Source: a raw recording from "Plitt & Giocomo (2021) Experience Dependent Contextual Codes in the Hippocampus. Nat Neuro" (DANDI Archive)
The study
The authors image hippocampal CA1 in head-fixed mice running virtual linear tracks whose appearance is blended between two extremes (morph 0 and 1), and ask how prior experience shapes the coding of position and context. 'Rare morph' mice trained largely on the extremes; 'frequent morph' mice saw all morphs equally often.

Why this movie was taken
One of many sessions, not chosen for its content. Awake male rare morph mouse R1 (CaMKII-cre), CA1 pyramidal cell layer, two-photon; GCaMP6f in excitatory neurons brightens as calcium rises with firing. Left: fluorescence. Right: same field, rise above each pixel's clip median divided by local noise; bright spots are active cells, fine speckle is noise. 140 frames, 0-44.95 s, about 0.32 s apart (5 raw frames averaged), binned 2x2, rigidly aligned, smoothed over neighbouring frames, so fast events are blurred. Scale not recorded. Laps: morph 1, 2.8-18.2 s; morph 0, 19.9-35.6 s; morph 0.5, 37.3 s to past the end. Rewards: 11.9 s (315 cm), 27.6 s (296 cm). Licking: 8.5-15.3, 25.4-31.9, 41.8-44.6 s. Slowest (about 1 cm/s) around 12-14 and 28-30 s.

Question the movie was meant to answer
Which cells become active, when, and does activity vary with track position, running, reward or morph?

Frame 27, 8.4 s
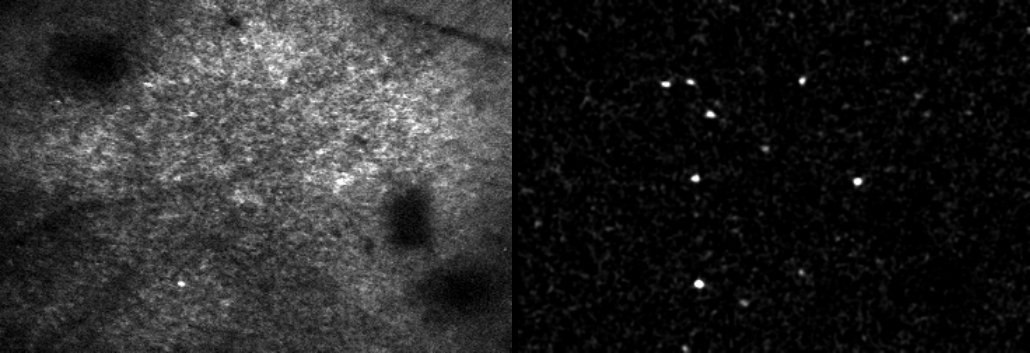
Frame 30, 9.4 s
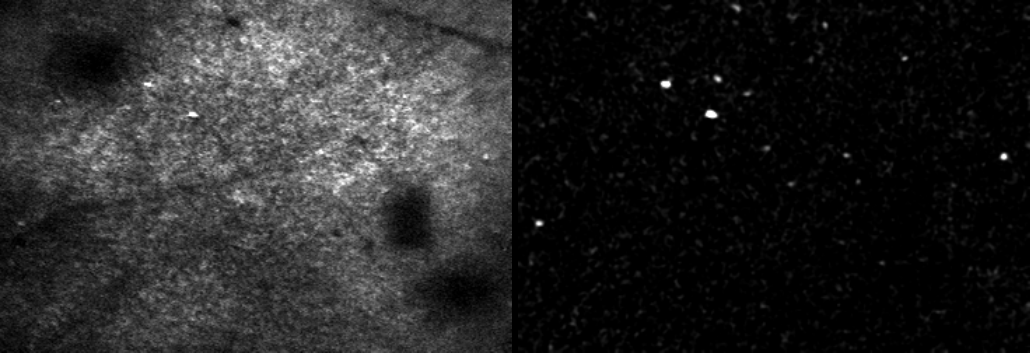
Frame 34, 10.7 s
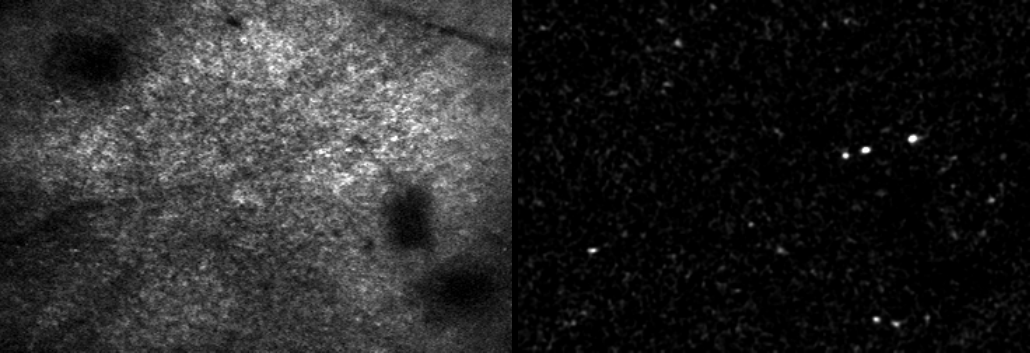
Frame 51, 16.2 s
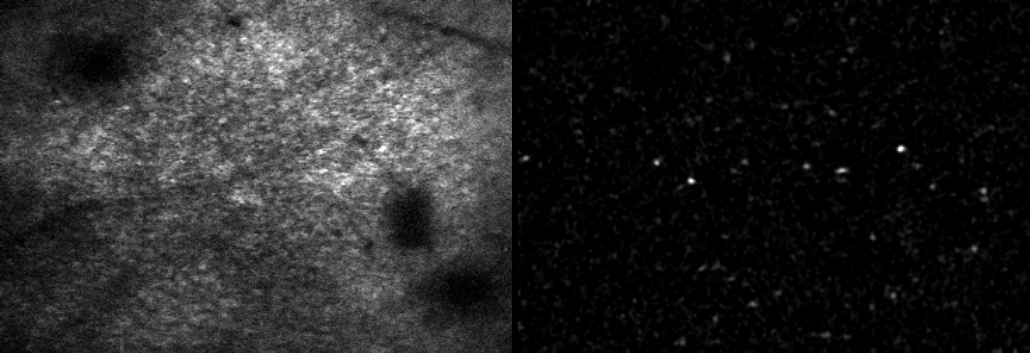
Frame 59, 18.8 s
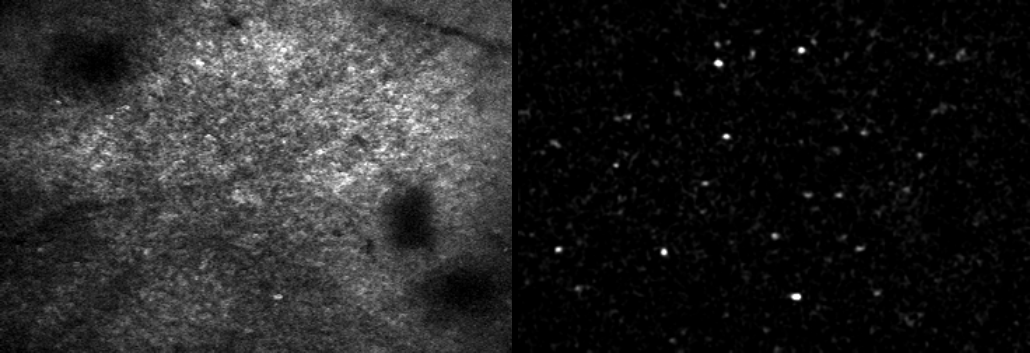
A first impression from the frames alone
A cell that fires on the approach to licking seems to shift its firing by about as much as the mouse shifts its lick position. Frames: a soma silent at 8.1 s is strong at 8.4-9.4 s, around lick onset in morph 1 (about 255-280 cm). By eye, the same spot is strong again at 41.1-41.4 s in morph 0.5, before the mouse reaches 216 cm and before licking at 41.8 s. The mouse also licked about 45 cm earlier on that lap. The spot is not evident around the morph 0 lick onset (25.2-25.5 s). It is also active just after the morph 0 start (20.0-20.4 s) and faintly after the morph 0.5 start (37.8 s). The notes recorded these events separately and did not link them. Established: some CA1 cells code reward approach or distance to goal. Inference: the cell may follow expected reward location or approach state, plus a lap-start field, more than fixed position. It leads licking by at least 0.7 s in morph 0.5 but rises at about lick onset in morph 1, so it is not a plain motor signal.

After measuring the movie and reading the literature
A cell's apparent link to licking looks coincidental
One memory-area brain cell fired near the start of licking on two of three laps of a virtual track, but such pairs are no commoner than chance in six movies, and in the one other session of this mouse the matching spot kept its place on the track although the lick position moved.

First, what could not be tested: whether this cell's firing place tracks lick position over a session. The clip has one lap per morph, and the source paper could not be opened.

What is seen: one soma, 1 of 342 active spots, brightens near lick onset on two of three laps, at 8.4-9.7 s in morph 1 and 40.8-41.4 s in morph 0.5, and around the start of the morph 0 and 0.5 laps. The spot stays in place to about a pixel. It is silent through morph 0 licking.

The reading that firing moves with licking is not supported. Half-rise moves from 263 to 190 cm, 73 cm, whereas lick onset moves 43 cm; the lead is 0.1 s on one lap and 1.0 s on the other. Blurring by about 0.3 s makes this suggestive, not decisive. Morph 0 licking began at 261 cm, almost as in morph 1, with no response, so a morph gate must be added.

Chance suffices. Seven of 342 spots were active near first lick on at least two laps, against 8.4 expected; shifting this cell's own trace in time gives two or more hits in 26% of shifts. None of the five other movies has an excess either (lowest P 0.15).

The same field appears in rec_15970432, moved by 42 pixels, with an active spot exactly where this cell is predicted (1.3% by chance). It half-rises at 67 cm in morph 1 and 63 cm in morph 0.5. Lick position moved by +27 cm (first bout) or -39 cm (main bout), so the field followed neither. There, 14 of 20 shared cells lie within 25 cm of the same place.

Some results do not favour my reading. In the main clip the cell is not at one fixed place, and only 4 of 12 shared cells are (2.1 expected, P = 0.15). The population there cannot separate a fixed map from a lick-shifted one. In 432 the tail of the cell's event also falls in the lick window on two of three laps. Identity across sessions is inferred.

The best explanation, inferred, is a context-dependent place cell with several or unreliable fields, or a field that differs by morph. Averaging blurs timing but cannot create the events; the short excerpt can create the apparent link. Reward-relative firing is already established when rewards are moved, nearest in PMC12229899 and PMC12229891. What is left as new is only an untested suggestion from one cell.

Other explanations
1. Reward- or lick-approach cell. For: near lick onset at two different places in the main clip. Against: lead 0.1 vs 1.0 s; shift 73 vs 43 cm; silent in morph 0 though licking began at 261 cm, nearly as in morph 1 (265 cm); field unmoved in 432. Not excluded if gated by morph and session. About 8%.
2. A field whose place depends on morph, unrelated to licking (about 270 cm in morph 1, 200 cm in morph 0.5, lap start in morph 0). Fits the main clip, but each is a single pass. About 17%.
3. Speed or deceleration signal. The mouse slows at both events, but also in morph 0 without a response, and speeds up at lap starts. About 3%.
4. Artefact. Neighbouring cells, motion and neuropil are made unlikely by the centroids and near-flat surround. Averaging 5 raw frames and 1-2-1 smoothing could not create the events but blur onset by about 0.3 s, enough to make timing look closer to, or further from, licking. The right panel's display saturates at 8.7-9.4 s. Choosing a 45-s excerpt with one lap per morph could easily create the apparent link. Events false: under 2%.

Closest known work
PMC12229899 (Sosa, Plitt & Giocomo 2025; opened), the nearest: when a hidden reward moved, a CA1 subpopulation kept its firing at the same position relative to reward; 4.8% of place cells 'remap near reward', 21.4% track-relative. Same: CA1, 450 cm virtual track, reward reference frame. Differs: planned reward moves, many laps, movement controls.
PMC12229891 (2025; opened): after a reward switch on a treadmill, 24.4% of reliable place cells space-referenced, 30.7% goal-referenced, 44.9% intermediate. Differs: tactile belt, repeated laps.
PMC6282985 (not opened, abstract): rat CA1 activity correlates with distance to goal.
PMC8893323 (source; could not be opened).
Nothing is left as new except an untested, one-cell suggestion that this occurs without a planned reward move.

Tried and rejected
Different neighbours, neuropil: rejected. Population shift with licking in the main movie, morph 1 to 0.5: undecided. The match is weak and broad (0.096 at zero, 0.078 at -40 cm; bootstrap difference -0.038 to 0.058), so it does not exclude a lick shift; the median field shift of 12 cells is -15 cm and 2 of 12 lie within 25 cm of the lick shift. The method does see anchoring where it is strong: 432, morph 1 vs 0.5, 0.445 at zero vs 0.220 at the first-lick shift (difference 0.149 to 0.287), 14 of 20 cells within 25 cm; 497, two morph 0 laps, 0.502 vs 0.349 (0.108 to 0.205). Other lap pairs have near-zero matches and say little; the one going the other way is 317, laps 2-3, -0.026 vs -0.003 (-0.047 to -0.009), both essentially no match.
Correction to my first version: for 432 I had used the second lick bout of the morph 1 lap (26.6 s) as lick onset; the first is at 23.6 s, 147 cm. Both are now given; the field moves with neither. Whole-frame registration of 432 failed; local matching worked.

